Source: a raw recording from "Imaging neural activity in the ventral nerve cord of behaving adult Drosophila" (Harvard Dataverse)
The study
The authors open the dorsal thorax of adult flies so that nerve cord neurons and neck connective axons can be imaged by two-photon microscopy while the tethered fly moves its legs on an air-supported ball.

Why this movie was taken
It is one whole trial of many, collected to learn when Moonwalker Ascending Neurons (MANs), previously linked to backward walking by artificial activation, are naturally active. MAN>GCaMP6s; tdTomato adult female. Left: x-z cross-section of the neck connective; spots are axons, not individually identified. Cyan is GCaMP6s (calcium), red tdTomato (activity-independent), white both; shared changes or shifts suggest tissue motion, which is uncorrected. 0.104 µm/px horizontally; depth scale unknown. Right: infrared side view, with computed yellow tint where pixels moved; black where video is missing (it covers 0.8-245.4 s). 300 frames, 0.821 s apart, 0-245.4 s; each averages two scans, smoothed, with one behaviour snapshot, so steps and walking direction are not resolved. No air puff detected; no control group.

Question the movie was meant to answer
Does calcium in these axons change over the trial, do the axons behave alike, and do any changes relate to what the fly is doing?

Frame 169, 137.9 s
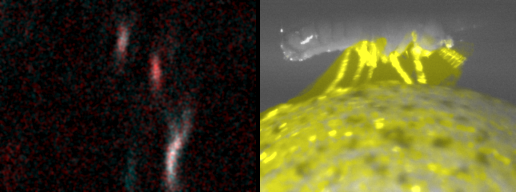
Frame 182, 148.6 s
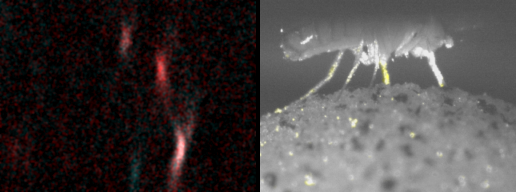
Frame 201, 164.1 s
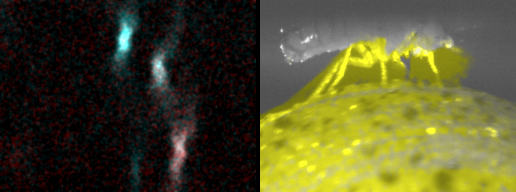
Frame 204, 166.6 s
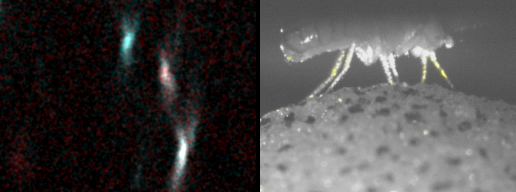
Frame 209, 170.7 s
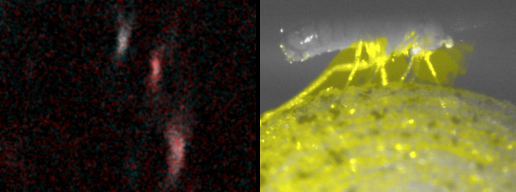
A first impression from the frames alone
Deep axon holds raised calcium for about 15 s while the upper pair stays nearly silent. Seen: the deep axon is near balance at 133.0, 137.9, 139.5 and 146.9 s while the middle axon stays tdTomato-dominated; elsewhere (229.8-230.6 s) the pair is high and the deep axon low. The two opposite patterns within one section argue against a global motion, focus or bleaching effect. Inference: the line labels axons with partly separate drives, perhaps a ventral MAN following sustained walking and dorsal MANs reporting specific events.

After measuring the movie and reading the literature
A deep neck axon stays active without its neighbours
In one of 12 movement bouts of one fly, a deep nerve fibre in the neck kept its calcium high for about 17 seconds while two nearby upper fibres, which always rise and fall together, stayed below their usual level.

Moonwalker ascending neurons run from the nerve cord to the brain. The driver used here labels a dorsal and a ventral pair, and the source paper analysed only the dorsal pair, which rise together (r = 0.96) when the fly pushes down with all legs. The reader saw a deep axon active for 15 s while the upper pair was quiet.

The limits first. This happened in 1 of 12 movement bouts and a comparable long episode appears in 0 of 3 other movies. Two unrelated traces would give a window this divergent about one time in four (p = 0.23). The axons cannot be traced, and walking direction, turning and push-downs cannot be scored in these snapshots.

Still, the observation is real. After registration, the deep axon's GCaMP/tdTomato ratio averages twice its median over 132-147 s with tdTomato at 1.06 times median, while the upper axons sit at their 27th and 30th percentiles. A mask following the brightest tdTomato gives the same result and confirms the reverse pattern near 230 s. Bleaching, saturation, focus and background do not explain it, and scan averaging or contrast treats all axons alike. 'Nearly silent' is too strong: the pair shows a small decaying bump.

Over the trial the upper axons are almost identical (0.97), as expected for the published pair, and the deep axon shares little with them (0.26-0.29). Weak deep-dorsal coupling recurs in 2 of 3 other flies (0.26-0.50); in the third it is 0.82, perhaps bleed-through.

Does the deep axon report sustained walking? Its correlation with smoothed ball movement is 0.71, the pair's about 0.5, but leaving out this bout gives 0.68 and 0.61, so most of the difference is this episode. Deep is above median in 10 of 12 bouts and the pair in 10-11 of 12. Timing does differ in this movie: deep rises at 10 of 13 onsets, the pair at 2-3. That lead does not repeat: in fly4 the dorsal pair rises at onset. Fly4's deep axons do correlate with movement (0.32, 0.41) but only 0.31 with each other, which would suit a sided signal. The link is not significant in fly1 and untestable in fly3.

The best account is a separately driven axon, possibly a ventral MAN, seen in a bout where the dorsal pair happened to stay low. Identity and cause are inferred. The nearest papers opened are the source, with no ventral trace in the text read, and a screen reporting pushing, backward-walking and weak forward-walking encoding for MANs without separating the pairs in the passages read. What is left as new is small: one deep axon's independent time course. Reanalysing all archived MAN trials, dorsal and ventral separately, against the three-axis ball data would decide it.

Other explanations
1. Focus, tissue motion or bleaching (~3%). For: shift SD about 4 px. Against: ratio to tdTomato, deep red CV 0.08, opposite patterns in one section, episode survives a mask that follows tdTomato.
2. Scattered background GCaMP (~3%). For: background green correlates 0.24-0.33 with movement. Against: background 1.05-1.22x in the window, deep 2.17x.
3. Off-target axon, ascending or descending, or several merged axons (~40%). For: not identified; the possible left partner is a GCaMP-only streak that correlates only 0.24-0.29 with it. Against: the paper says the line labels a dorsal and a ventral pair; fly4 shows two deep axons.
4. Deep reports turning, speed or one leg rather than walking (~50%, compatible with a separate axon). For: bout means range 0.78-1.67; deep low while moving at 229.8 s; fly4's two deep axons correlate only 0.31. Against: nothing decisive; ball-blur test uninformative (r -0.14).
5. Nothing special in deep: the pair simply made no push-down event in this bout (compatible; ~50%). For: deep is up in 10 of 12 bouts anyway. Against: the deep run is the trial's longest. Push-downs cannot be scored in these snapshots.
6. Chance overlap of two independent signals (compatible): p 0.23.

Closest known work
PMC6197219 (opened, nearest): same data; dMANs correlated and push-linked; ventral pair named but set aside. Left as new: a time course for one deep axon, independent of the dMANs, in one trial.
PMC10076225 (opened by keyword): the ascending-neuron screen includes MAN-spGal4; MANs encode pushing and backward walking, more weakly forward walking. Passages read do not separate dorsal from ventral; ROIs may hold more than one axon; Extended Data Fig. 7a and Supplementary Table 1 not seen and may contain ventral ROIs. Walking-coded ascending axons are an expected class.
PMC7710706 (opened by keyword): MDN targets include ascending neurons; nothing on MANs in the passages returned.
PMC10168698 (abstract only): brain-wide activity tracks walking bouts.
PMC11446846 (abstract only): halting circuits; not MANs.

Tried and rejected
Focus, motion, bleaching, saturation and background as causes: rejected. Active opposition of deep and dorsal axons: not supported (r +0.26 to 0.29; p 0.23). Deep as a clearly better walking reporter than the pair: mostly lost when this bout is removed (0.68 against 0.61). Deep leading movement onset as a rule: main movie only; fly1 3 of 10 up (p 0.73), fly4 6 and 8 of 10 (p 0.22, 0.12), where the dorsal pair rises instead (8 of 10, p 0.003-0.007). Ball-texture orientation as a turning proxy: uninformative. Lateral faint spots in fly1 and fly3: unusable ratios. First registration run failed on a library argument.

